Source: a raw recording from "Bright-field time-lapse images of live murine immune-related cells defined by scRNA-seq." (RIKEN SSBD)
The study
The depositors filmed single live mouse cells in bright field, then isolated them with an automated cell picker and assigned each a type by single-cell RNA sequencing. One set covers three cell lines (T cell, leukemia, hematopoietic progenitor), the other primary blood CD4+ T, CD8+ T and B cells.

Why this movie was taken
It is one of many recordings in a collection pairing live-cell images with sequencing-defined types. This cell was assigned to the leukemia line; the three lines were apparently imaged as a mixture (inferred from the file name). Greyscale transmitted light, Nikon Ti2-E inverted microscope, 20x objective, one focal plane; brightness is optical contrast and depends on focus, not a reporter. 30 frames, 1 min apart, 0 to 29 min. The 32 x 32 µm crop appears re-centred on the cell in each frame (inferred), so travel across the dish cannot be read. Frames were enlarged 4x from 100 x 100 px (0.08 µm per pixel as shown), with fixed contrast and none dropped or averaged. No treatment or control is recorded; medium, temperature and substrate are unknown.

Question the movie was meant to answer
The record states no specific one; neutrally, what do the cell's shape, outline and internal texture look like over 29 min, and do they change?

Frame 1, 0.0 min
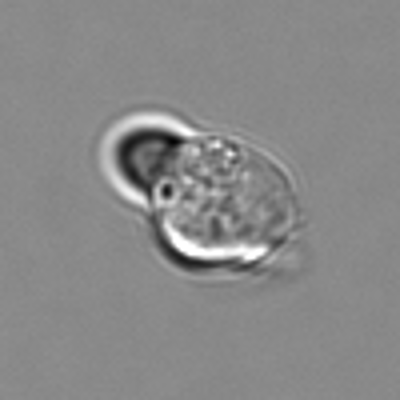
This is a single living mouse leukemia-line cell, a blood cell that grows without normal restraint. Its plasma membrane rests on a thin actin-myosin cortex, and its shape reflects a balance between cortical tension, internal pressure and adhesion. In other leukocytes, actin polymerisation pushes out thin sheets at the front, myosin contraction squeezes the rear into a knob-like uropod, and membrane that detaches from the cortex swells into a bleb. With no treatment recorded, the movie simply asks how the cell's shape, outline and interior behave over 29 min, in a cell later typed by its RNA.

The cell is strongly asymmetric at the start. A granular body about 11 µm across joins, at a slight neck, a smooth rounded lobe roughly 6 µm wide. The body holds many fine granules and vesicles, including bright ones near the neck and a round, dark-centred inclusion beside it, possibly a vacuole or lipid droplet; no nucleus can be outlined with confidence. The lobe shows little internal texture and a strong halo, so it probably lies at a different height. It could be a uropod, a large bleb or a small attached cell or fragment. Opposite it, the cell carries a faint, thin fringe, perhaps a lamella. Front and rear cannot be assigned from one frame, but the intact, refractile outline suggests a living cell.

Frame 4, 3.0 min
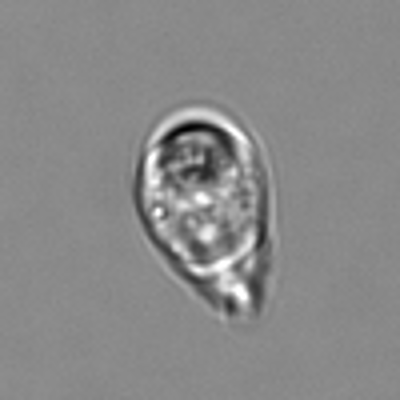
The cell pivots about its lobed end while it reshapes its cortex, and now has a clear long axis: one broad, rounded end and a narrow, forked tail. The neck is still present at 2 min but gone at 3 min, leaving a teardrop about 17 µm long, with the former lobe now a wide cap continuous with the granular body. That makes a separate attached cell or fragment unlikely. Judged against faint marks that stay fixed in the background while the crop follows the cell, this rounded end stays within about 1 µm of its starting place, as if held there or simply at rest.

At the opposite pole, the faint fringe sharpens into pointed processes by 2 min and then a tail about 4 µm long. This pole swings by about 5-6 µm between 2 and 3 min, so it is not pinned to the dish; it is more likely a mobile process that is probing or being drawn in, probably by actomyosin contraction. Granules shift too, and the dark-centred inclusion can no longer be identified, perhaps moved or out of focus. A still lobe facing a restless pole would suit a uropod opposite an exploring front, but the cell has not yet travelled far enough to show it.

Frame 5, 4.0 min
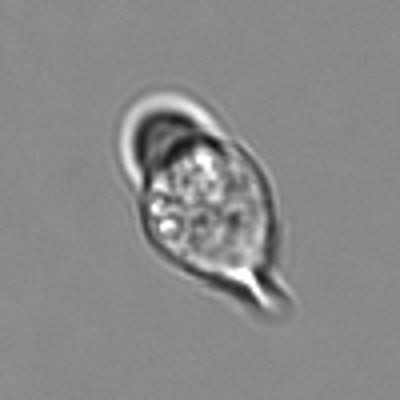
The cell narrows again behind its rounded end, so the lobe stands apart from the body once more. It is about 6-7 µm wide, smooth and almost free of granules, with a dark arc at its base holding back the granular cytoplasm. In the dish the lobe does not advance: its head lies within about 1 µm of where it was at 0-3 min, while the body swings back by roughly 27° and its far end moves about 5 µm. The lobe is therefore more likely uncovered as the body tilts off it, and pinched by a contracting band of cortex, than newly pushed out as a bleb. The arc may be that band, or the body's edge seen through a lobe at another height.

The opposite pole has drawn into a narrower, nearly single stalk, and the whole cell has lengthened from about 17 to 20 µm, all of it on the stalk side. A rounded end that keeps its place through two changes of outline strengthens the idea that it is a uropod, though the strong halo shows only that it is thick or high, not that it adheres.

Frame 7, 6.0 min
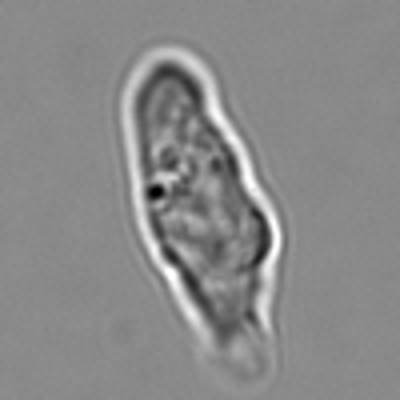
The cell starts to travel: its flap-bearing pole pushes forward and the lobed end follows. At 5 min the dark arc has gone and granular cytoplasm extends into the lobe, so the neck has probably relaxed, although a change in height could also hide the arc; the lobe itself has still not moved. Over the next minute the thin pole advances by more than 10 µm across the dish and the cell centre by about 9 µm, while the lobe lets go of its site and trails by about 5 µm. Because the front outruns the rear, the cell lengthens from about 21 to 27 µm and narrows, redistributing volume rather than growing.

The leading pole at 5 min is a broad, faint, thin flap, still present at 6 min as a rounded fringe beyond a tapered base. Its position at the front revives the lamella I had discounted, probably driven by actin, and makes the lobe a trailing rear, so the uropod reading is now well supported by movement.

A flank bulge suggests uneven cortical tension. The round, very dark inclusion near the membrane may be an earlier bright vesicle with focus-inverted contrast.

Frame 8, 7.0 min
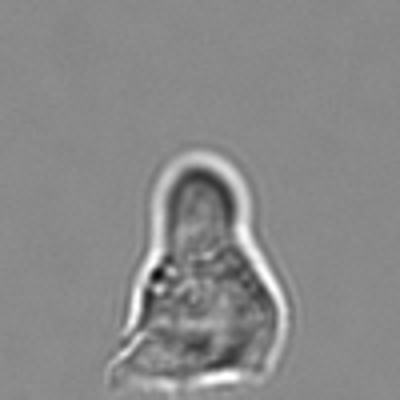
The cell pulls its rear forward and piles its cytoplasm into the front, turning the column into a bell with a rounded lobe about 7 µm wide above a flared base roughly 12 µm across. The lobe travels about 10 µm across the dish in this minute, while the visible leading margin gains only about 3 µm, so the visible length drops from about 27 to 19 µm; the off-centre crop could still hide thin membrane beyond the base. The dark inclusion is carried forward about 8 µm beside two bright vesicles, as expected if the body contents flow toward the front. In other leukocytes, RhoA and myosin contraction drive this kind of rear retraction (PMC7073024), and that is the likely motor here.

Granules crowd below a returning neck, leaving the lobe smoother, so the lobe is probably constricting again as it is dragged along. The broad base with its drawn-out corner fits a spreading, actin-driven front, and the lobe behaves as a trailing uropod. Together with the previous minute, this is one crawling step: the front extends first, then the rear releases and catches up.

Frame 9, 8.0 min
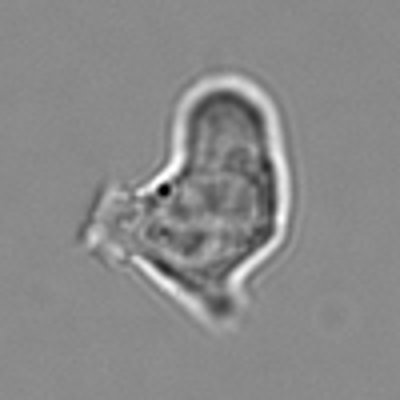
The cell splits its leading side into two different extensions: a thin flap on the flank carrying the dark inclusion, and a short, blunt point. The flap, about 4 µm long and 6 µm wide, has weak contrast and an uneven, folded edge, as expected of a thin actin-driven lamella. The point is narrow and dark-tipped, so it may be a second, thicker protrusion or a corner of the front already being withdrawn.

A nearly straight margin joins them, as if a contractile actomyosin edge were held taut between two attachments. The corners stay roughly 12 µm apart, but the line between them tilts by about 30°, which argues against a base pinned at two fixed sites.

The rounded lobe persists, slightly wider, and follows by about 3-4 µm across the dish, still on the trailing side. Faint structures now lie inside it, weakening the idea that a neck seals it off. The competition is therefore between flap and point for the direction of the front, rather than between lobe and flap.

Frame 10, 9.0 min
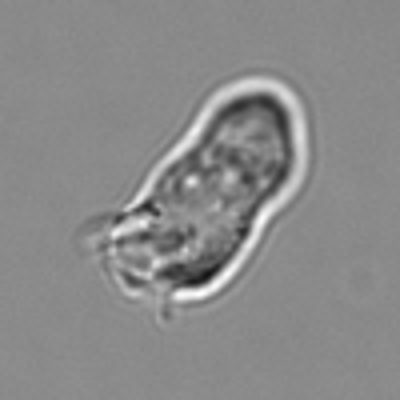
The cell moves on toward its flap and resolves its two-pronged front into one long axis. Its centre advances about 3 µm across the dish in the flap's direction and the lobe follows by roughly 2-4 µm, so the flap has probably won the competition and the blunt point has been folded in. A fibre about 2 µm long and 1 µm wide now projects from this side. It lies about 7 µm from where the point ended a minute ago, so it is not the point's tip left stuck in place; it may be a new thin process or a piece of membrane carried forward. The flap is now a faint veil beside bright and dark ridges, probably ruffled or buckled membrane at a working front.

The taut edge I described between flap and point now bows outward, so tension there has probably fallen or internal pressure has pushed it out. The cell stays about 20 µm long, suggesting rearrangement rather than elongation. Its rounded lobe now points almost opposite the flap, with granules farther inside and only a shallow waist on one flank, so cytoplasm is continuous across the neck. A front that advances while the lobe trails keeps the lobe as the uropod.

The dark inclusion is no longer identifiable; a bright vesicle farther inside could be the same body at another focus.

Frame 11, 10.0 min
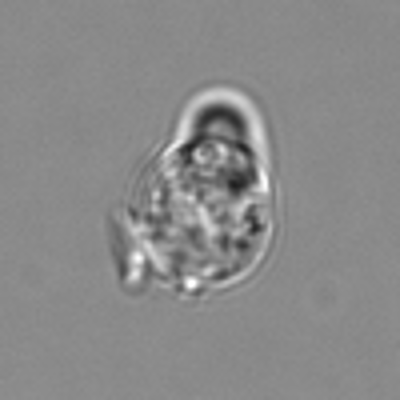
The cell draws its front back and rounds up its body, leaving a narrow, clear lobe at the rear. In one minute its length drops from about 20 to 16 µm, while the granular body widens from roughly 9 to 11-12 µm. The shortening comes from the flap side: its membrane retreats about 6 µm across the dish and the cell centre slips back about 2 µm, while the lobe moves only about 1 µm. The body's thick halo has thinned to fine fringes, so it has probably flattened against the substrate, though a focus shift could contribute. The lobe keeps its thick halo and probably stands higher.

A dark arc again separates smooth cytoplasm from granules, with a ring-like vesicle about 2-3 µm across just beneath it. The lobe has not grown outward, so granules have probably withdrawn from an existing lobe as its neck tightened, rather than a new bleb forming.

The thin fibre is gone and a small bright knob sits on the margin about 5 µm away from its place, so one cannot be taken for the remains of the other. The flap persists as a compact fold with bright spots, probably crumpled membrane of a front that has lost its hold. The uropod stays where it was while the front collapses.

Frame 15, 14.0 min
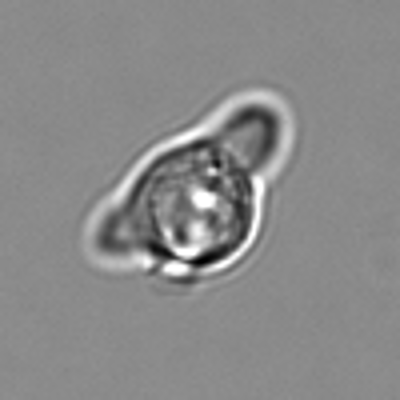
The cell keeps one smooth lobe for four minutes while its front probes in several directions. The lobe lengthens into a finger about 5-6 µm wide by 11 min and stays, with its head within about 1.5 µm of the same place in the dish up to 13 min and a dark inclusion near its base. It seems to swing because the body turns about it. This strengthens the uropod idea: in other leukocytes, vesicles often gather near a contracted rear, and a uropod can stay anchored while new front extends (PMC3808352).

The far pole is a narrow dark tail at 11 min, a faint thin fringe at 12, a blunt cone at 13 and a smooth second lobe at 14, each pointing elsewhere in the dish. The fringe was probably a brief lamella; the new lobe may be pressure-driven. At 14 min the cell shifts about 3 µm in roughly the direction of this second lobe and the finger is dragged after it by 2-3 µm, so this pole is leading again.

The body's halo thickens again by 11 min, so any flattening was temporary. At 14 min an 8-9 µm round contour encloses bright and dark patches. It could be the nucleus, though a rounded body acting as a lens could look similar.

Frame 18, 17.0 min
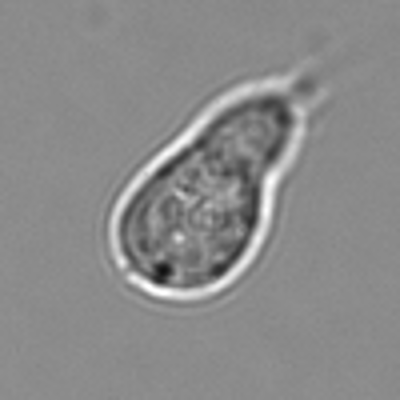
The cell crawls steadily toward its broad pole, about 11 µm in three minutes, with the finger trailing behind. It flows into each front protrusion in turn. The second lobe has been overtaken by the body by 15 min, while small membrane tags edge the broad pole. At 16 min a new blunt lobe about 6 µm wide and a pointed tail extend from the body; by 17 min the cell is a smooth pear about 19 µm long. The blunt lobe's outer edge does not draw back across the dish but gains about 1 µm, so cytoplasm has probably filled it and made it the new front. The pointed tail, lying off this axis, has been withdrawn, as if competing protrusions are resolved within a minute or two.

The finger alone persists, widening as granules enter it, so it is no sealed bleb. It is pulled forward about 5 µm between 16 and 17 min, and thin straight processes and a dark knob now project several micrometres from its tip, back toward where it has been. They are probably retraction fibres left by a uropod pulling free.

The bright patches and round contour I suggested might be a nucleus vanish by 16 min, so lensing by a rounded or tilted body is more likely.

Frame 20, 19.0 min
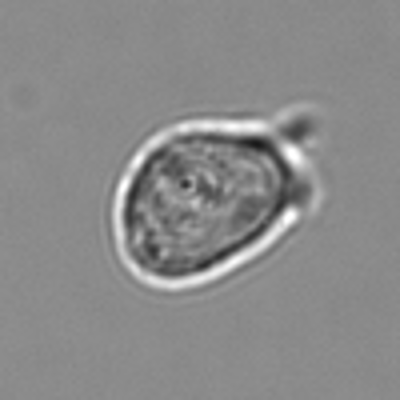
The cell reverses, moving about 8 µm in two minutes toward the pole that had been its rear. The broad former front retreats by almost 10 µm across the dish, while the finger end advances over its old site and fills with granules. The waist fades to a shallow bend by 18 min and is gone by 19, as the cell shortens from about 19 to 16 µm and becomes a broad egg. The finger has therefore been swallowed by a body moving into it, rather than drawn back into a body that stayed still or shed.

The thin processes thicken into a bundle about 4-5 µm long at 18 min, then shorten to two stubby tags on either side of a flattened margin. Their outer ends stay within about 3 µm of the same place while the body closes on them. Probably this membrane is still attached there and the cell recoils along it as the broad front loses its hold; a true switch of polarity, with the old rear becoming the front, would look similar. The opposite pole stays smooth, without a visible lamella, as expected of a pole that is now giving way.

A dark inclusion with a bright rim sharpens at 18 min and then dims, perhaps a vesicle or droplet passing through focus.

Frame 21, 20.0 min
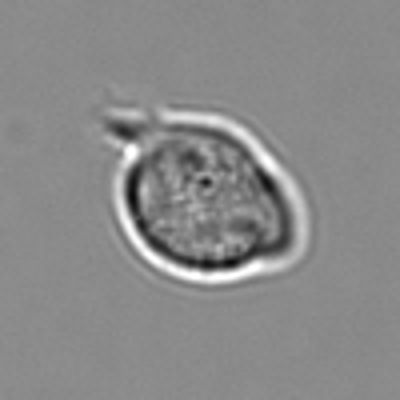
The cell has set up a new axis within a minute, with a short, folded tail on one flank and a shallow, rounded bulge almost opposite. The body stays about 16 µm long, so this is mainly a redistribution of cortex and membrane, with a shift of about 3 µm across the dish, toward the tail's flank more than away from it. The bulge is about 7-8 µm wide and 2-3 µm deep, and its outer zone holds few granules. A crease on one side and a weaker halo mark it off. It lies within 1-2 µm of where one of the old tags sat, so the cell may still be attached there; a locally weak cortex swollen by internal pressure, or a thinner, actin-driven protrusion, are alternatives.

The tail, about 3 µm long, lies roughly 100° around the outline from the old tags and more than 10 µm from either in the dish. A dark inclusion and a grey patch, probably the same two as before, keep similar positions, which argues against the whole cell having turned. The tags have therefore probably been absorbed while a new tail formed, rather than sliding and merging within a minute. Because the cell shifts toward its side, this tail is not simply a trailing rear.

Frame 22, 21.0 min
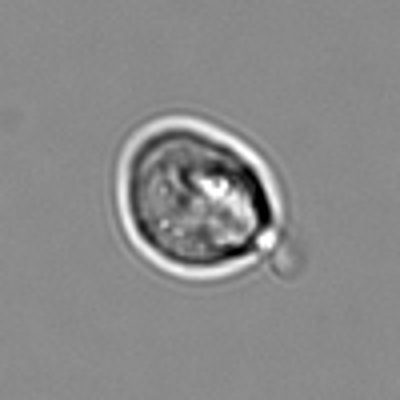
The cell has exchanged the shapes of its two ends within a minute, while staying almost in place: its centre moves only about 1.5 µm. The bulging end is now narrow, with a tail remnant, while the former tail end is smooth and broadly rounded. The bulge has disappeared into an egg-shaped body about 15 µm long and 12-13 µm wide. Beyond its narrow tip, a bright knob about 1.5 µm across joins a faint membrane flap extending roughly 3 µm, just where the bulge had been in the dish. Probably cortical contraction pulled the bulge's cytoplasm inward and left thin membrane crumpled or attached, while the tail at the other end was absorbed. The cell could instead have rolled about half a turn, carrying its old tail across, but that should have displaced it unless it slipped. The dark inclusion and grey patch can no longer be matched confidently, so rolling is not excluded.

Bright patches edged by dark bands now fill the narrow half, much as at 14 min. Their return within a minute of an evenly granular interior again suggests lensing by a steeper or tilted body, rather than a newly formed organelle. Neither end shows a stable front.

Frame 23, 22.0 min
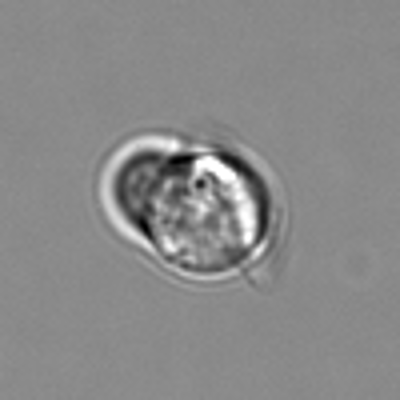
The cell moves off toward its faint flap and leaves a smooth lobe about 7 µm wide behind it, joined to a rounder granular body about 10 µm across. Its centre advances about 4-5 µm across the dish, while the lobe's outer margin does not move outward beyond the old edge of the cell. The lobe is therefore the part of the former broad pole that lags, rather than a new protrusion. Overall length stays near 14-15 µm, so this is redistribution, not growth. Dark wedges and a notch on either side mark a neck, so a band of cortex there has probably contracted as the granular body pulled away. Faint texture inside the lobe fits some cytoplasm passing through the neck, rather than a freshly formed, clear bleb.

The lobe keeps its thick halo while the body's has thinned, as at 10 min, so the body may again sit lower or flatter. The bright knob opposite the lobe is gone, leaving a faint flap with a thin line. This flap has advanced about 3 µm with the body, so it is not stuck where the knob was; it could be a small lamella at the new front, with the lobe as a re-formed uropod. A dark, bright-rimmed inclusion has sharpened, probably by coming into focus.

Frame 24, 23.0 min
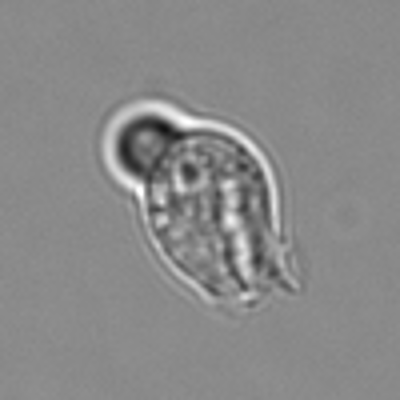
The cell keeps advancing on its granular side while its smooth lobe stays behind and is pinched into a tighter knob, so it lengthens overall from about 14-15 to 19 µm in one minute. The centre moves almost 4 µm and the far margin about 6 µm across the dish, but the lobe only about 1 µm. The lobe narrows from about 7 to 5 µm and becomes nearly spherical, losing its faint texture at a sharper neck. Probably a contracting cortical band has pushed granular cytoplasm back into the body, although a lobe lifted out of focus would also look clear. This fits a uropod at rest while the front extends.

At the opposite pole, the faint flap gives way to a blunt, uneven margin with a pointed process about 3 µm long. Since this margin is moving forward, it is a ragged front rather than an anchored or retracting tail. Long bright and dark streaks run toward it. They may be surface folds drawn lengthwise by tension, and their rapid appearance argues against a new organelle. The bright-rimmed inclusion, now larger and paler, lies near the neck, as at 14 min; defocus could explain its apparent growth.

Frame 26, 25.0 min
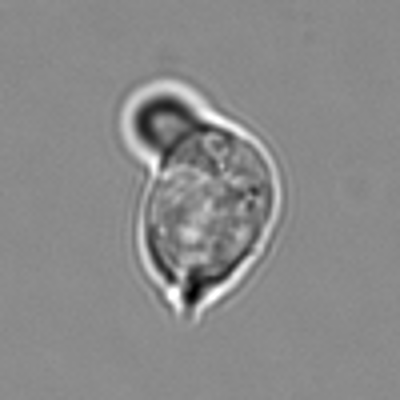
The cell gathers its ragged front into a single tapering process, then draws it in and widens its body, while the lobe at the other end persists and hardly moves. By 24 min the margin and pointed process have become a tapered stalk, and the cell has lengthened from about 19 to 22 µm. A minute later it is about 18 µm long with only a short stub. The stalk ends about 6-8 µm to one side of the earlier margin, and its tip then retreats about 3 µm, while the lobe stays within about 1 µm of its site. The stalk is thus a mobile, unsuccessful extension rather than an anchored tail, and cortical contraction probably returned its cytoplasm to the body. Its contrast inverts while the lobe's halo does not, so it probably also changed height, perhaps lifting clear of the substrate.

At 24 min the lobe lengthens and its neck broadens, with faint texture inside, before a dark arc marks its base again. This weakens progressive pinching and suggests that cytoplasm moves back and forth through the neck. The cell has the axis of a polarised leukocyte, with a resting uropod and a front that fails to take hold. The long streaks have vanished, supporting transient folds, and a curved boundary below the neck could be a fold or nuclear edge.

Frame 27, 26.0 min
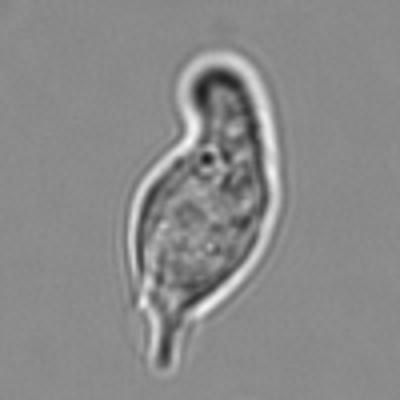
The cell opens its neck and stretches its front out again, lengthening from about 18 to 25 µm in one minute as its body narrows. The centre moves about 5 µm across the dish and the far tip about 10 µm, while the lobe stays within about 0.5 µm of its site. The dark arc across the lobe's base has gone, one flank now runs smoothly from body to lobe, and only the other keeps a concave bend. Granules and a bright vesicle reach well into the lobe, leaving just its tip clear. Probably the constriction relaxed and cortical squeezing of the body drove cytoplasm both into the lobe and outward at the front, much as at 5-6 min, though this time the rear has not let go.

At the leading pole a stalk about 4-5 µm long and 2 µm wide is back, with a small membrane tag at its base. Its tip lies far from the earlier stub, so it is a new or re-extended process rather than stuck membrane or a uropod. At 25 min the outline there was open-ended, so part of the earlier stalk may only have tilted out of focus.

The curved boundary has vanished, which weakens a nuclear edge. A dark, bright-rimmed inclusion at the bend may be the earlier ring-like vesicle at another focus.

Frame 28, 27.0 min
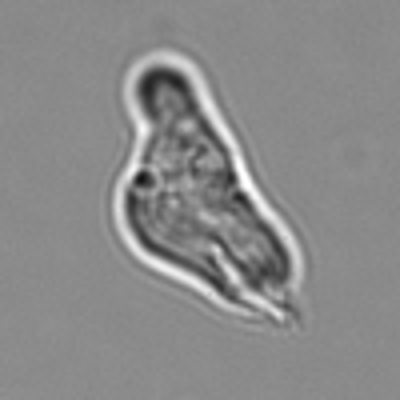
The cell swings its front to a new heading about its resting lobe, and splits that front instead of extending a single stalk. The long axis turns by roughly 35° and the far end sweeps about 14 µm across the dish, while the lobe's head does not measurably move. A bright cleft, about 7-8 µm long and edged by dark bands, now separates a tapered prong from a blunt, rounded one about 5 µm wide, with ragged membrane at the ends. Probably two protrusions have pushed out side by side, leaving membrane infolded between them; a surface ridge seen from above could look similar. Such a wide sweep argues against an anchored tail or uropod at that end.

Total length changes little, from about 25 to 23-24 µm. The clear-tipped lobe remains open to granular cytoplasm. The dark, bright-rimmed inclusion, probably the same one, now lies against the flank membrane about 2 µm farther from the lobe's tip. It faces a small notch on the opposite flank, possibly an early constriction, but one frame cannot show that.

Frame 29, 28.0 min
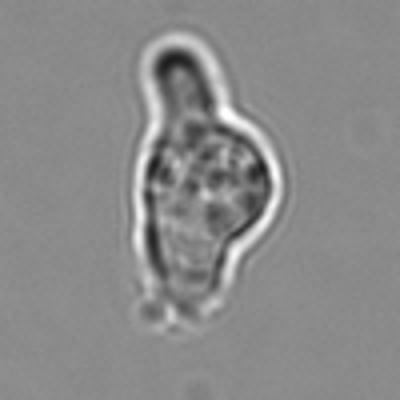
The cell swings its front back, folds the split end into one column and swells on one flank, keeping its length near 23 µm. The far end sweeps about 9 µm across the dish, again about a lobe that stays within 1 µm of its site. The two prongs and the cleft are gone, leaving a trunk about 6 µm wide that ends in crumpled membrane tags and a small grey knob. Cortical tension has probably closed the infolding and squeezed cytoplasm into the body, while surplus membrane gathers at the tip. Loss of the cleft in a minute supports a transient fold.

The formerly straight flank now bulges into a granular dome, and the bellied flank is nearly straight. Cytoplasm may have pushed out where the cortex weakened, but the cell may instead have rolled about its long axis, which would also explain why the dark inclusion cannot be matched. The notch I suspected as an early constriction did not tighten.

The lobe is now a clearer finger about 5 µm wide, so granules probably withdrew from it. Coarse bright and dark patches fill the dome, again perhaps lensing by a rounder body.

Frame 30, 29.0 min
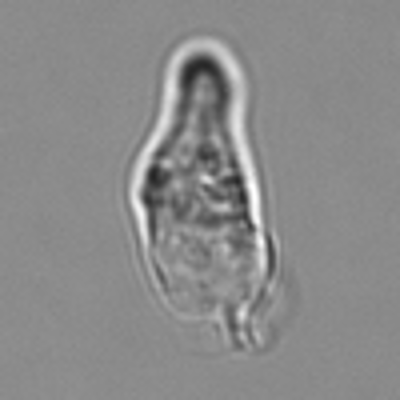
The cell takes another crawling step: it advances about 9 µm across the dish toward its spreading pole, and the lobe, which had rested at one site for several minutes, is pulled along by about 8 µm. Because front and rear move together, overall length stays near 23-24 µm. The flank dome empties and the trunk widens from about 6 to 9 µm, ending in a smooth, low-contrast margin with a very faint veil beyond it. This leading half probably received the dome's cytoplasm and flattened, perhaps with an actin-driven lamella, although a tilt out of focus could also weaken its edge. The coarse patches now stop roughly halfway along the cell, where the fine-grained region begins, which fits a thicker, lens-like half meeting a thinner one.

The crumpled tags give way to a forked, fibre-like process about 3 µm long at one corner of the front. The finger's shoulder has smoothed into a cone, with granules re-entering its base; this again argues against a sealed neck. Its release is the movement expected of a uropod, since Rho signalling is needed for rear detachment in migrating T cells (PMC2808253), though nothing here reports Rho or myosin.

Over 29 min the cell remained intact and highly deformable, without visible division or death. It ended about 45 µm from where it began, led in most of its large moves by the thin or ragged pole.

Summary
This mouse leukemia-line cell crawls like a polarised amoeboid leukocyte, in steps: a thin or ragged front probes and advances while a smooth, rounded lobe rests behind as a probable uropod, then the lobe lets go and catches up. Faint background marks stay fixed while the crop follows the cell, so its travel can be read: it ends about 45 µm from its start, after a winding path of about 100 µm. From 0 to 5 min it pivoted about a lobe that stayed within about 1 µm of one site. It then moved about 17 µm in two minutes (5-7 min), stretching to about 27 µm at 6 min and shortening into a bell as the rear followed. After its front split and partly collapsed (8-10 min), the finger-like lobe rested again (10-13 min) and then trailed as the body advanced about 11 µm (14-17 min). The cell reversed by about 8 µm onto its old rear and rounded to a 16 µm egg (17-19 min), lost a clear axis (20-21 min) and set off again with a re-formed lobe behind (22 min). The lobe then held its place while the front extended, withdrew and swept sideways (23-28 min), and in the last minute the whole cell moved about 9 µm. The cell did not visibly divide or die. Probably actin pushes the front and myosin contraction squeezes the body and rear, but no reporter shows this.

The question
The movie answers the question for outline and partly for texture. The cell's shape clearly changes throughout: it is lobed at 0 min, flap-bearing at 8, egg-shaped at 19, knobbed with a ragged pole at 23, and elongated with a forked process at 29. Visible length varied between about 14 and 27 µm, without evidence of growth, and many of the changes follow from front and rear moving at different times. Its texture also changes: granules leave and re-enter the lobe, and streaks or coarse patches come and go (14, 23, 28-29 min). The meaning of these internal changes is less clear, because one focal plane cannot separate moving contents from tilt, surface folds or lensing. No nucleus was reliably identified. Two other leukemia-line cells in the collection also moved with a thin or ragged pole ahead and a smooth lobe behind, but three untreated cells cannot show what typifies this line.

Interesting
1. The smooth lobe stays almost still in the dish for minutes (0-5, 10-13 and 23-28 min) and then jumps after the body (6-7, 15 and 29 min). I am confident that it is usually the trailing end; that it is a molecular uropod is likely but unproven. Adhesion as the reason it stays is only a guess. Ezrin and myosin reporters with interference reflection microscopy would test both.

2. The ragged pole makes flaps, prongs and fibres, and often sweeps 5-14 µm in a minute (2-3, 24-28 min). These are mostly mobile front protrusions rather than anchored tails, and only some lead to travel. An F-actin reporter would show which are lamellae and which are pressure-driven, and a more adhesive surface would test whether the front fails for lack of grip.

3. The cell reversed at 17-19 min, closing on thin processes left at its rear, and had a lobe behind it again at 22 min. It may have recoiled along attached membrane, or its polarity may have reset. The reversal is clear; the cause is not. Faster 3D imaging with a membrane dye would show whether the fibres stay attached, and mild myosin inhibition would test whether contraction drives the recoil.

